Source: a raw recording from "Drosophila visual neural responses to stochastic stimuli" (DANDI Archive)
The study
The authors change ion channel expression in single cell types of the fly motion-detection circuit and ask how the timing of excitatory and inhibitory inputs sets the speed tuning of the direction-selective T4 and T5 cells. The collection holds two-photon recordings made during visual stimulation, including control flies and flies with the potassium channel slowpoke or the sodium channel NaChBac expressed in Mi1.

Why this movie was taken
It records axons of Mi1, an excitatory medulla input to T4, in the optic lobe of a living female fly overexpressing slowpoke in Mi1. Single fluorescence panel: GCaMP6f, brighter when calcium rises, excited at 930 nm. Stimuli were used in the session, but what was shown during this clip is not stored. The clip runs 0 to 59.69 s, 195 frames about 0.31 s apart, each averaging 4 raw frames (1087-1866 of 11577), so faster changes are blurred. Times assume 13 Hz; the series header says 3 Hz, taken to be an error. Frames appear already motion-corrected (black margins or jumps possible), with 1 px smoothing, fixed contrast and 2x enlargement. Bleaching is uncorrected. Horizontal stripes or uniform flicker are probably stray stimulus light. Scale and orientation are unknown.

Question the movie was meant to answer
Does calcium in these Mi1 axons change over the minute, and if so where, when and how fast?

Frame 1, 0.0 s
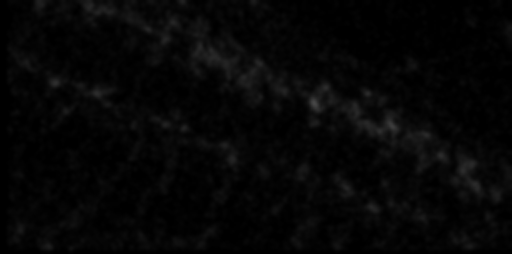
Mi1 neurons repeat once per column across the medulla, so each one reports light changes at one point in visual space. Earlier work shows that Mi1 receives glutamate in layers M1 and M5, largely from the lamina cell L1. Its ON responses need inhibitory glutamate-gated chloride channels, but losing them in Mi1 alone does not abolish the response and GABA receptors contribute, so the sign inversion spans several synapses (PMC6845231). When light rises, this inhibition falls and Mi1 depolarizes, making it an ON cell. Calcium then enters its terminals and drives acetylcholine release onto T4 dendrites in layer M10, where timing relative to other inputs shapes T4's direction and speed tuning. These Mi1 cells overexpress slowpoke, a calcium-activated potassium channel that should hasten repolarization and could shorten or shrink calcium responses. The minute ahead tests whether GCaMP6f calcium changes in these arbors.

Mi1 arbors here form a patchy band crossing the neuropil, with a thinner, fainter row of varicosities running roughly parallel. Such bands fit arborizations of neighbouring columns in two medulla layers, since Mi1 branches in M1, M5 and M9/10; the broader band is possibly the M9/10 terminals, but orientation is unknown. Faint strands beside the thinner row may be connecting neurites.

GCaMP6f is dim throughout, and no column stands far above the others, consistent with low calcium. One frame cannot establish rest, because the brighter patches, including those in the close-up, could reflect denser membrane or more indicator rather than activity.

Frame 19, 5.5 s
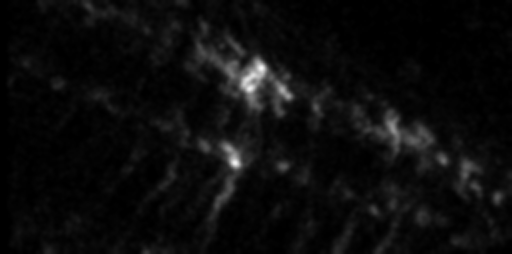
Calcium has risen sharply in one or a few neighbouring Mi1 cells. GCaMP6f stayed close to its starting level through 4.6 s, then by 5.5 s rose strongly in a cluster of the broad band, in varicosities of the thinner row and in a neurite continuing beyond them. A weaker rise appears in columns further along the band, while arbors at the opposite end stay dim. This patchiness argues against stray light; a small focus shift could add to it but would not easily explain so large a rise.

The joint rise in both layers suggests depolarization spreading through whole cells and opening voltage-gated calcium channels. A local light increment relieving L1 inhibition is a likely trigger, though the stimulus is unknown. Slowpoke overexpression evidently does not abolish calcium entry.

The earlier dim signal now looks like a low-calcium baseline. Because the lit neurite continues past the thinner row, that row is probably an intermediate layer such as M5.

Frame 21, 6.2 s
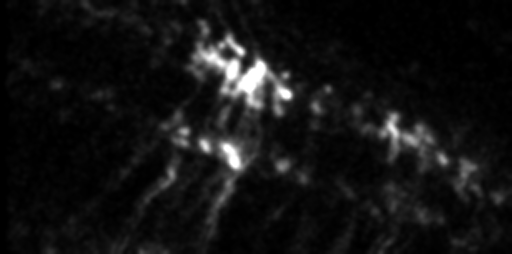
Calcium is still climbing in the responding Mi1 cells, and neighbouring columns have joined them, so more cells are active than the one or few suggested earlier. The central cluster keeps brightening through 6.2 s. Branches on its previously dim side follow, along with thinner-row varicosities and a second neurite. The more distant columns, already raised at 5.5 s, change little or dim slightly after 5.8 s, and the far opposite end stays dark.

This staggered timing argues against a uniform flash. It would fit a bright feature sweeping across retinotopic columns, but different response latencies could also explain it. GCaMP6f responds in a few tenths of a second, so the continued rise probably reflects ongoing calcium entry that outpaces extrusion and any slowpoke-driven repolarization.

Faint fibres now extend past the broad band on its outer side. If these are cell-body fibres, the band is more likely M1 than the M9/10 terminals suggested earlier. The brightest varicosities are clipped, hiding their peak.

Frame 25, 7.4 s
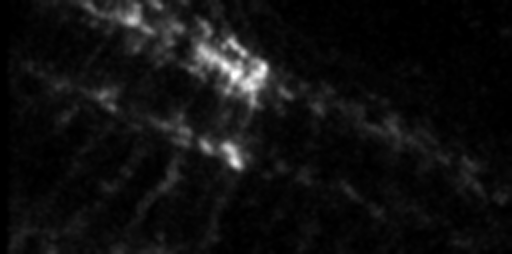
Calcium is now falling in the Mi1 cells that responded first, while columns at the formerly dark end of the band begin to rise. The distant columns, active by 5.5 s, fade mostly between 6.5 and 7.1 s. The central cluster holds longer, losing its edge nearest those columns first, then dims clearly by 7.4 s. From 6.8 s the dark end brightens modestly, and by 7.4 s varicosities on that side of the thinner row have joined it, again suggesting activation of both layers of the same cells.

This order strengthens the idea of a bright feature sweeping across retinotopic columns, although fixed latency differences remain possible. The arbors look blurrier at 7.4 s, so a focus shift may exaggerate the last step.

The decline probably reflects repolarization closing calcium channels, followed by calcium extrusion. Slowpoke may hasten it, but GCaMP6f's own decay and the unknown stimulus prevent attribution without control flies. Residual calcium persists in the central varicosities after their neurites have largely faded.

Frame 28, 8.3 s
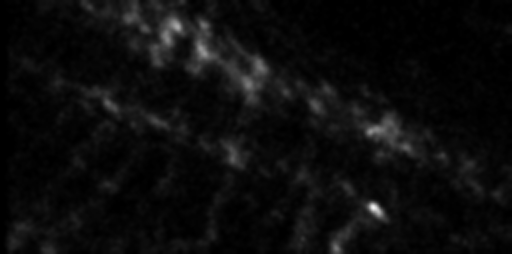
Calcium is now falling across the first group of Mi1 cells while the distant columns, which had faded by 7.1 s, become active again. The central cluster dims in both layers. Columns between it and the formerly dark end rise briefly at 8.0 s, then fade by 8.3 s. In the distant group, a neurite appears at 7.7 s and its thinner-row varicosity brightens a little through 8.0 s. At 8.3 s that varicosity jumps to about seven times its starting level, and the band arbor directly above it rises about fourfold in the same frame.

This second rise, about three seconds after the first, suggests a new depolarization rather than latency differences to one event. The intermediate columns' late rise also weakens a single orderly sweep; a second feature or irregular flicker would fit better. Several arbors and neurites sharpen around 8.0 s, so a focus shift may contribute.

Slowpoke overexpression evidently leaves these cells able to respond again soon after calcium has cleared. Because the varicosity and the arbor above it rise together, they probably belong to one cell, with the stronger signal in its deeper process.

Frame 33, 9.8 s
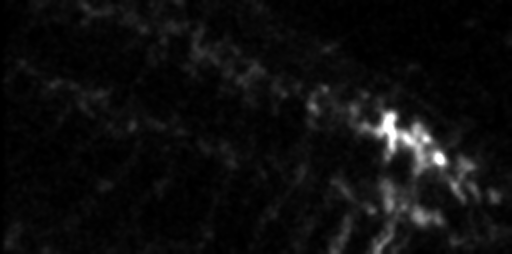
Calcium first clears from almost all the Mi1 arbors, then surges in a new, local group of cells. The band, the thinner row and the varicosity that peaked at 8.3 s all fade together and are near baseline by 9.2 s, most of the varicosity's loss occurring within about 0.6 s. That speed fits calcium extrusion plus GCaMP6f's own decay, so slowpoke's share cannot be separated.

At 9.5 s a few varicosities in the distant columns rise faintly. By 9.8 s these columns light up strongly in the band, the thinner row and the connecting neurites, some beyond the clipping limit, while the rest of the array stays low. This restriction argues for local depolarization, probably by a bright feature in their part of visual space, rather than stray light or a general focus shift.

The earlier varicosity rises only about twofold beside this surge, so it probably belongs to a different cell from the brightest band arbors.

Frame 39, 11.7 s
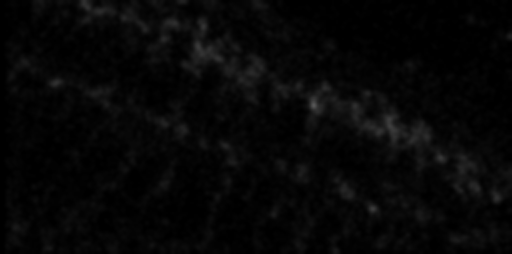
Calcium peaks in the distant group of Mi1 cells and is then cleared, returning the whole array to low calcium. The surge grows slightly to about 10.2 s, reaching adjacent arbors on the side of the central cluster one frame after the main group. Columns on the outer side rise more modestly, about two- to threefold, in the same frames. It begins to fall by 10.5 s, drops steeply by 10.8 s and is near baseline by 11.4 s. The central cluster and the opposite end never join, so this event looks like local activation, spreading slightly inward, rather than a feature sweeping across the array.

At the peak, at least three neurites light up, and two can be followed from the band past the thinner row. This supports depolarization of whole columnar cells and the M1/M5 reading of the layers.

Neurites peak about one frame before the brightest band arbors and start to fade first, but once falling, both layers and the neurites lose half their signal in a similar 0.5–0.6 s. Different cells, or clipping that hides the band's true peak, could explain the small lag without different clearance. Slowpoke may speed repolarization, but the roughly one-second decay also includes extrusion and GCaMP6f's own kinetics.

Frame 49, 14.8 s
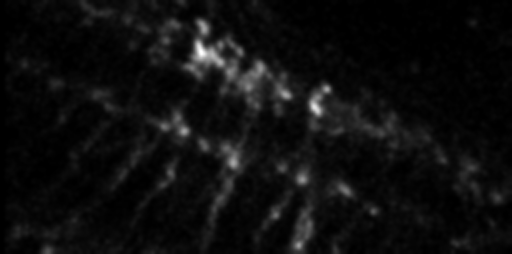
Calcium stays near baseline in the Mi1 arbors for almost three seconds after the last event, then rises abruptly in a broad block of mid-array columns. GCaMP6f barely changes through 14.2 s, which supports the low-calcium baseline. Some neurites become faintly visible from 13.8 s, either early calcium entry or a slight focus shift.

By 14.8 s the central band arbors, the corresponding varicosities of the thinner row and at least five roughly parallel neurites have lit up, while band columns toward both ends stay low. This bounded response fits a local light increment covering several retinotopic columns. They rise within about 0.6 s, so any sweep across them is faster than these frames resolve.

In two columns a neurite can be traced from the band through the thinner row and beyond it, firmer evidence that whole Mi1 cells depolarize together. Swellings along some neurites also brighten, perhaps small side arbors. Slowpoke overexpression still permits strong, rapid calcium entry after a long quiet period.

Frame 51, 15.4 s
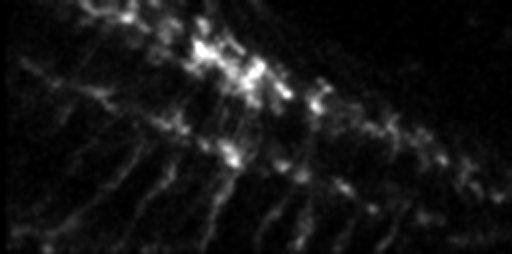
Calcium keeps rising in the mid-array Mi1 cells while columns toward both ends join, turning the bounded response into one that spans most of the array. The central band arbors brighten most by 15.1 s, with several reaching the clipping limit, and then roughly hold. The band at one end climbs through both steps, with more than half of its gain already present by 15.1 s, and arbors at the other end rise more modestly and mostly by 15.4 s. Thinner-row processes and neurites on both flanks join them, while an isolated bright band column and some central varicosities already dim.

Recruitment toward both ends does not fit one feature sweeping in a single direction. An expanding bright region, separate bright patches or slower responses in the flanking cells could each produce it. Several processes also look sharper, so a slight focus shift may add to the weaker gains, but the dark background argues against stray light.

Several fine neurites now bridge the two layers in the centre, indicating that multiple neighbouring cells contribute. The central plateau probably means that calcium entry is coming into balance with extrusion, though clipping hides part of it.

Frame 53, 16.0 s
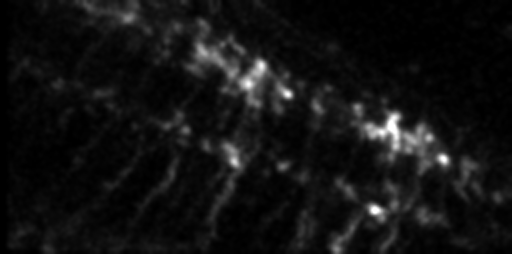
Calcium is now falling in the central Mi1 cells and the flank that lit strongly by 15.4 s, while it surges in the opposite flank, which had risen only modestly. The fading side loses its thinner-row signal and fine neurites first, while the central band arbors and their largest varicosity retain residual calcium. These opposite changes within one field argue against stray light or a general focus shift.

In the surging group, the outer band arbors brighten mostly by 15.7 s and then level off, while those nearer the centre keep climbing to 16.0 s. A thinner-row varicosity and the neurite beyond it also light up abruptly only in the last step, possibly belonging to one of these later cells. The isolated column between the two groups keeps fading, so activity does not simply spread outward from the centre. A separate bright patch, or one moving inward, would fit better than the expanding region suggested earlier, though differing latencies remain possible.

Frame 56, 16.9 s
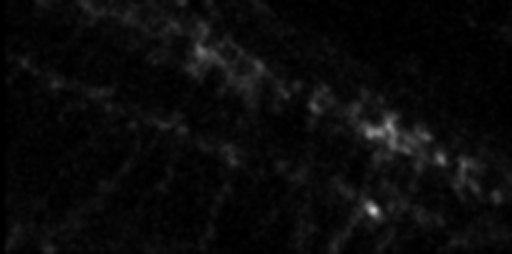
Calcium peaks in the late-responding flank of Mi1 cells and then clears, ending the array-wide response. Around 16.3 s the flank's band arbors hold at or near the clipping limit, while its thinner-row varicosity and the neurite running beyond it still brighten. The central cells and the opposite flank are already falling, so each group keeps its own timing. The late flank then drops steeply by 16.6 s, and by 16.9 s most arbors are dim, with modest residual calcium in the band.

The thinner-row varicosity stays bright longest, but the band arbor directly above it, which rose with it at 16.0 s, falls nearly alongside it. Their adjoining neurite, probably part of the same cell, loses half its signal in about 0.3 s against nearly 0.6 s in the varicosity. This fits slower clearance in bulky swellings than in thin processes, although clipping hides the true peak. The rest of the flank's band probably fades sooner because other cells were recruited earlier, not because the layers differ.

The rapid fall fits closing calcium channels followed by extrusion; slowpoke may contribute, but GCaMP6f's decay prevents isolating its share.

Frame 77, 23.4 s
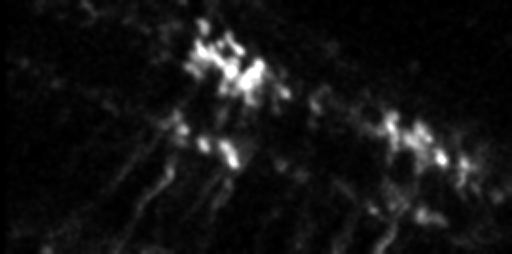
Calcium stays low across the Mi1 arbors for about five seconds, then surges in two separate groups of columns. The residual signal, including the late varicosity, is nearly gone by 17.8 s, and GCaMP6f then only fluctuates weakly through 22.2 s. The late flank responds first: it begins to rise at 22.5 s, is strongly lit by 22.8 s and is near its peak by 23.1–23.4 s. The central band arbors follow, rising mainly from 23.1 s and reaching the clipping limit by 23.4 s. The columns between the groups stay low. This gap argues against stray light or a general focus shift. The lag of about half a second fits two bright patches, or one feature moving across visual space and driving the intermediate columns weakly.

Each group also lights thinner-row varicosities and neurites beyond them, again consistent with whole-cell depolarization. In the late flank, the varicosity that outlasted its neighbours at 16.9 s stays weak while others beside it brighten, and band activity shifts outward. Different cells are probably recruited this time, which favours changing input over fixed latencies. Slowpoke overexpression still permits large calcium entry after a long pause.

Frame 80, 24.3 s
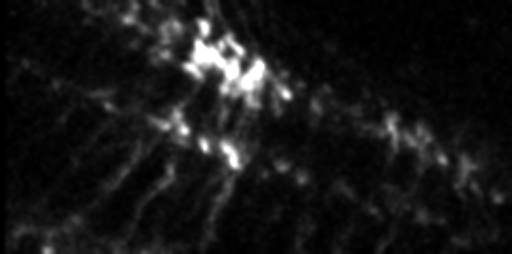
Calcium is still rising or holding high in the central Mi1 cells while the late flank clears and the opposite flank starts to respond. The central band arbors spread further into clipping through 24.0 s, then roughly hold, so entry probably still matches or exceeds extrusion. The late flank's neurite and thinner-row arbors fade from 23.7 s, and its band, after a brief gain in one column, follows by 24.3 s. Opposite-flank band arbors rise mainly in the last step, with their thinner-row processes. Calcium has thus risen in order from the late flank through the centre to the opposite flank within about 1.5 s. One bright feature crossing their part of visual space would fit, but the weakly responding columns between the first two groups leave separate patches or latency differences possible.

Fine fibres extending outward from the band, probably cell-body fibres, become visible again. A faint third row of arbors also appears deep to the thinner row on the opposite-flank side by 24.0–24.3 s. It could be the M9/10 terminals that contact T4, supporting the M1/M5 reading. Focus softens briefly at 24.0 s, but the opposite trends cannot be a focus effect alone.

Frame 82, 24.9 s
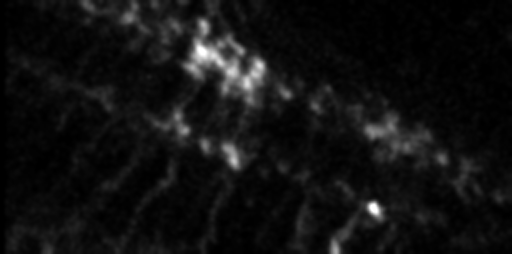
Calcium is now falling in the central Mi1 cells, while a new, very local rise begins in the late flank. The central band arbors start to leave the clipping limit by 24.6 s and drop clearly by 24.9 s along with their thinner-row varicosities, so extrusion now exceeds entry. The opposite flank also weakens, making its response brief and any shift of activity in that direction short-lived.

In the late flank, one thinner-row varicosity stays dim through 24.6 s, then reaches the clipping limit within a single frame as the neurite beyond it brightens. The band arbor directly above it, on the flank's central side, roughly triples in the same frame, while other band arbors gain little. This repeats the pairing seen at 8.3 s and suggests one Mi1 cell depolarizing in both layers, with stronger calcium entry or heavier indicator loading in its deeper process. Focus softens at 24.9 s, which could exaggerate the central decline but not create this isolated surge. A small bright feature is a plausible trigger.

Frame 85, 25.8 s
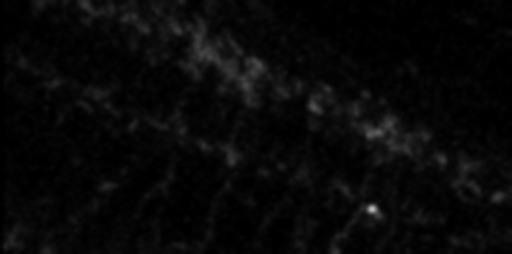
Calcium is clearing from the central Mi1 cells and, a little later, from the locally activated late-flank cell, so the array is heading back toward low calcium. The central band arbors lose signal at every step and keep only a faint residue by 25.8 s, while most of their thinner-row varicosities and neurites are already dim by 25.2–25.5 s. The arbors look sharper at 25.2 s yet dimmer, so the decline noted at 24.9 s was mainly a real calcium fall rather than focus softening.

The late-flank varicosity stays at the clipping limit through 25.2 s, with its neurite still bright, then both fade. The varicosity again outlasts the neurite, which loses half its signal about twice as fast, supporting slower clearance in bulkier compartments. The band arbor above the varicosity peaks in the same frame and falls at the same rate, and a faint process joins the two from 25.5 s. They very probably belong to one cell, whose varicosity has stronger calcium entry or heavier loading.

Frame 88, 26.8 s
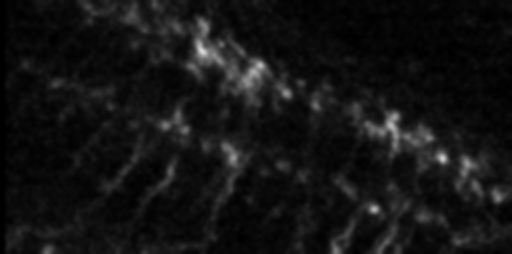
Calcium finishes clearing from the Mi1 arbors, then rises almost simultaneously in many columns as light appears to increase across the display. The late-flank varicosity fades into its surroundings by 26.5 s and the central band loses its residue. By 26.8 s, a single frame later, the central band, the late-flank band and columns beyond it have all brightened, roughly three- to fivefold over their resting level, along with thinner-row varicosities and several neurites in both regions. Columns between the two groups and toward the opposite end gain less.

In the same frame the weak light between and outside the arbors rises several-fold everywhere, with faint stripes, as stray stimulus light would. It adds only a few grey levels, far less than the arbors gain, so the calcium rise is real. The coincidence makes a widespread light increment the likely trigger, depolarizing many Mi1 cells at once, though with uneven strength. This differs from the staggered recruitment around 15 s, when the background stayed dark.

A second late-flank neurite now lights beside the one active at 24.9 s, suggesting that a neighbouring cell has joined. Slowpoke-overexpressing cells in the centre thus respond again about two seconds after their last fall began.

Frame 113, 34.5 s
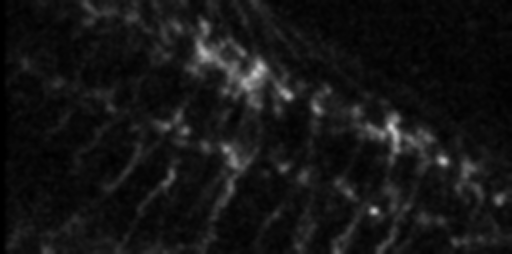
Calcium falls from its peak but does not return to the earlier resting level, then rises again across many of the same cells. The stray light stays on, and by 28.6–31.8 s the central band settles at about twice its level before 26 s and the late flank at about 1.5 times, after allowing for that light. The isolated column is nearly back to rest, so the plateau is not simply added light. Steady illumination probably keeps Mi1 partly depolarized after the transient response to the increment.

From 32.0 s the stray light begins to fluctuate from frame to frame. Late-flank band arbors, the columns beyond them and their neurites rise within one frame, to three to five times rest by 32.3–32.6 s. The central band gains less and jumps only at 34.2 s, already easing by 34.5 s. The opposite flank remains weak. Onset with the fluctuating light makes a flickering stimulus the likely driver, with cells in different parts of visual space weighting it differently.

The pattern resembles 26.8 s, and the similar amplitude suggests little lasting fatigue or bleaching. Fibres outside the band, probably cell-body fibres, reappear; sharper focus may exaggerate the rise.

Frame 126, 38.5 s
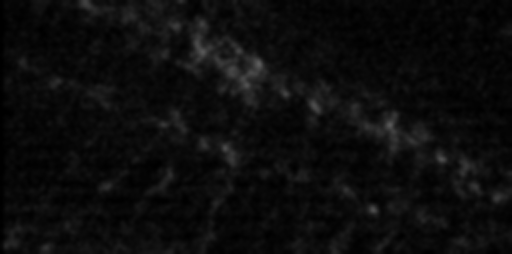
Calcium stays raised in the Mi1 array while the light flickers, then falls in two steps toward the plateau held before 32 s. After a small dip from 34.5 to 35.1 s, the central and late-flank band arbors hold through 36.3 s with frame-to-frame fluctuations, averaging about three to four times rest. At 36.6–36.9 s the stray light becomes steady again, and the late flank loses much of its band, varicosity and neurite signal. The centre and its neurites persist to 37.8 s. By 38.5 s the centre has also fallen, but only to about twice its level at the start of the clip, leaving band arbors and traces of neurites visible.

The response thus lasts about as long as the flicker, nearly five seconds from its first signs, and probably reflects repeated depolarization with calcium entry roughly balancing extrusion. It also shows that slowpoke overexpression does not restrict these cells to brief calcium transients. The earlier match to 26.8 s holds for spatial pattern but not duration, since that response, to a single step of light, had largely decayed within about 1.2 s.

The centre's later fall could reflect slower kinetics or different local input. Softer focus at 38.5 s may exaggerate the final drop.

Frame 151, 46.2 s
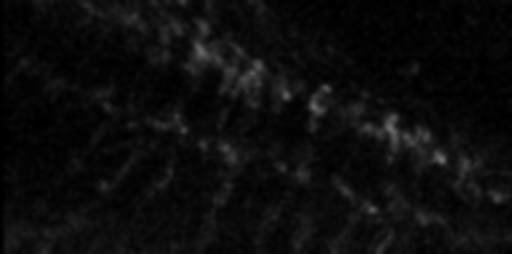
Calcium first stays near its plateau in the Mi1 array, then rises moderately for about four seconds when the light flickers again, without reaching the earlier peaks. While the light is steady, one band arbor at the edge of the central group brightens through 40.9 s and its neighbours in that group barely change. This suggests a small local calcium entry, perhaps just one cell depolarizing slightly.

From 41.8 s the stray light fluctuates once more. It falls to about half at 42.2–42.5 s, and GCaMP6f dims across the whole array in step, as ON cells should do when light drops. By 42.8–43.4 s calcium recovers and climbs, most strongly in the late-flank band arbors and their neurites, which reach about four to six times rest, and less in the edge arbor and the rest of the centre. It stays raised, with fluctuations, to about 45 s and eases by 46.2 s.

Fine processes sharpen in many of these frames, so small focus shifts may add to the changes. The match in timing to the flickering light nevertheless favours visually driven depolarization shared by many columns. Slowpoke could damp such responses, but that cannot be tested here.

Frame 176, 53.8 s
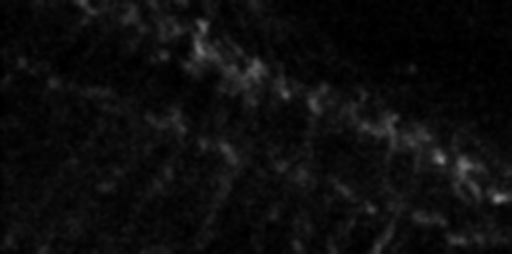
Calcium rises modestly in the central Mi1 cells, then about four seconds later in the late flank and the columns beyond it, still well short of the earlier full responses. The late flank and the isolated column drop back at 47.1 s, just as the stray light becomes steady. By 48.3–49.5 s the central band, its edge arbor first, brightens to nearly four times rest with its thinner-row varicosities and neurites, while the late flank stays low. The centre eases from 49.8 s and is mostly back to its plateau by 50.8 s. Because the stray light is steady throughout, this rise cannot be tied to a light change that spread across the display. A local feature, a small eye movement over a pattern or spontaneous depolarization could each explain it.

At 52.0 s, as the stray light starts to fluctuate again, one band arbor at the far end roughly doubles within a frame. Its neighbours, several late-flank neurites and a thinner-row varicosity follow by 52.6 s. These deeper processes then weaken by 53.8 s, while the outermost band arbors stay raised.

Focus may add to the sharpened neurites, but onset with the flicker suggests visually driven depolarization, strongest in the outer columns. Slowpoke may limit the size of these rises, which this clip cannot test.

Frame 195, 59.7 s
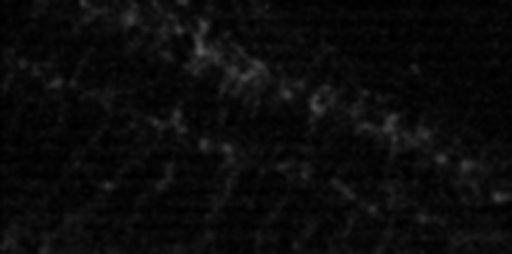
Calcium makes one more modest, widespread rise in the Mi1 array, then falls by the end of the clip. After dimming at 54.8 s, in a softer frame, the central and late-flank bands, thinner-row varicosities and many parallel neurites brighten together by 55.7 s. They dip at 56.0 s, when the stray light drops, and most band arbors peak around 56.6 s after it swings up again, below the strongest earlier responses. The light steadies at about 57 s, and by 57.8 s nearly all arbors are low; the slight gain at 59.1 s is no larger than ordinary fluctuation. The outer band arbors still raised at 53.8 s have mostly cleared. The late flank ends close to its starting level, while the central band remains about one and a half times above it.

Focus may exaggerate the rise, but its breadth and its match to the fluctuating light fit depolarization shared by many columns, probably driven by flicker.

Over the minute, these cells produced local, staggered and array-wide calcium rises, with onsets of about a second or less and clearance usually within one to two and a half seconds. Slowpoke overexpression therefore leaves Mi1 responsive; whether it shrinks or shortens the responses needs control flies and the stimulus record.

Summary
Mi1 cells repeat once per visual column. Light increments relieve inhibition that depends largely on L1 glutamate, with GABA also involved (PMC6845231). The resulting depolarization opens calcium channels and drives acetylcholine release onto T4. In this fly, Mi1 also overexpresses slowpoke, which should hasten repolarization. The broad band is probably M1 and the thinner row M5, with M9/10 terminals at most faintly visible.

The minute has two parts. Until 26.5 s the background is dark and calcium rises strongly in column groups: the centre from 5.2 s, the late flank alone at 9.8 s, most of the array in staggered order at 15–16 s, and late flank, centre and opposite flank in succession from 22.5 s. Another slowpoke fly, clipped at the same raw-frame range, shows clear sweeps along its array at similar times, so moving bright features are likely. At 26.8 s stray light steps up and stays on while many columns rise together. Calcium then stays above its earlier rest and rises during bouts of fluctuating light at 32–37, 42–47 and 52–57 s. Joint activity in both layers and their neurites indicates that depolarization spread through whole cells.

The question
Yes, calcium changes clearly and repeatedly. Rises were local (9.8 s), staggered across groups (14.8–16.9 s, 22.5–24.3 s) or widespread within one frame (26.8 s), in both layers and neurites. Strong rises took about 0.3–1.2 s and most cleared within one to two and a half seconds; the response from 32 s lasted nearly five. The start is low, but the end is fully low only in the flank, since the centre remains about one and a half times higher.

The movie answers whether and where clearly, but when and how fast only partly. Averaging, GCaMP6f kinetics, clipping and focus shifts limit timing. A true 3 Hz rate would make everything about four times slower, though the regular five-second light bouts fit 13 Hz better. It cannot show slowpoke's effect without matched controls; the control clip examined comes from another part of its session.

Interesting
One late-flank varicosity in the thinner row barely joins the surge at 9.8 s but outshines the band at 8.3 and 24.9 s. A band arbor directly above it rises and falls in the same frames and is joined to it by a faint process, so they are probably one cell with larger relative changes in its deeper process. Confidence is moderate. Sparse labelling with volumetric imaging would decide whether calcium entry or loading differs.

That varicosity outlasts its neurite at each of its three bright events, losing half its signal in about 0.5 s against 0.25–0.4 s. Larger volume relative to surface may slow extrusion. Other varicosities and neurites do not show this consistently, so confidence is low. Brief flashes with a structural marker and unclipped data would test it.

Responses weaken over the three light bouts in the centre and inner late flank, although the stray light fluctuates as much or more each time. The outermost columns hold steady, arguing against bleaching alone. Adaptation, focus drift or a less effective flicker sequence could explain it; I favour adaptation with low confidence. Repeating one sequence while tracking focus, in control and slowpoke flies, would separate these.

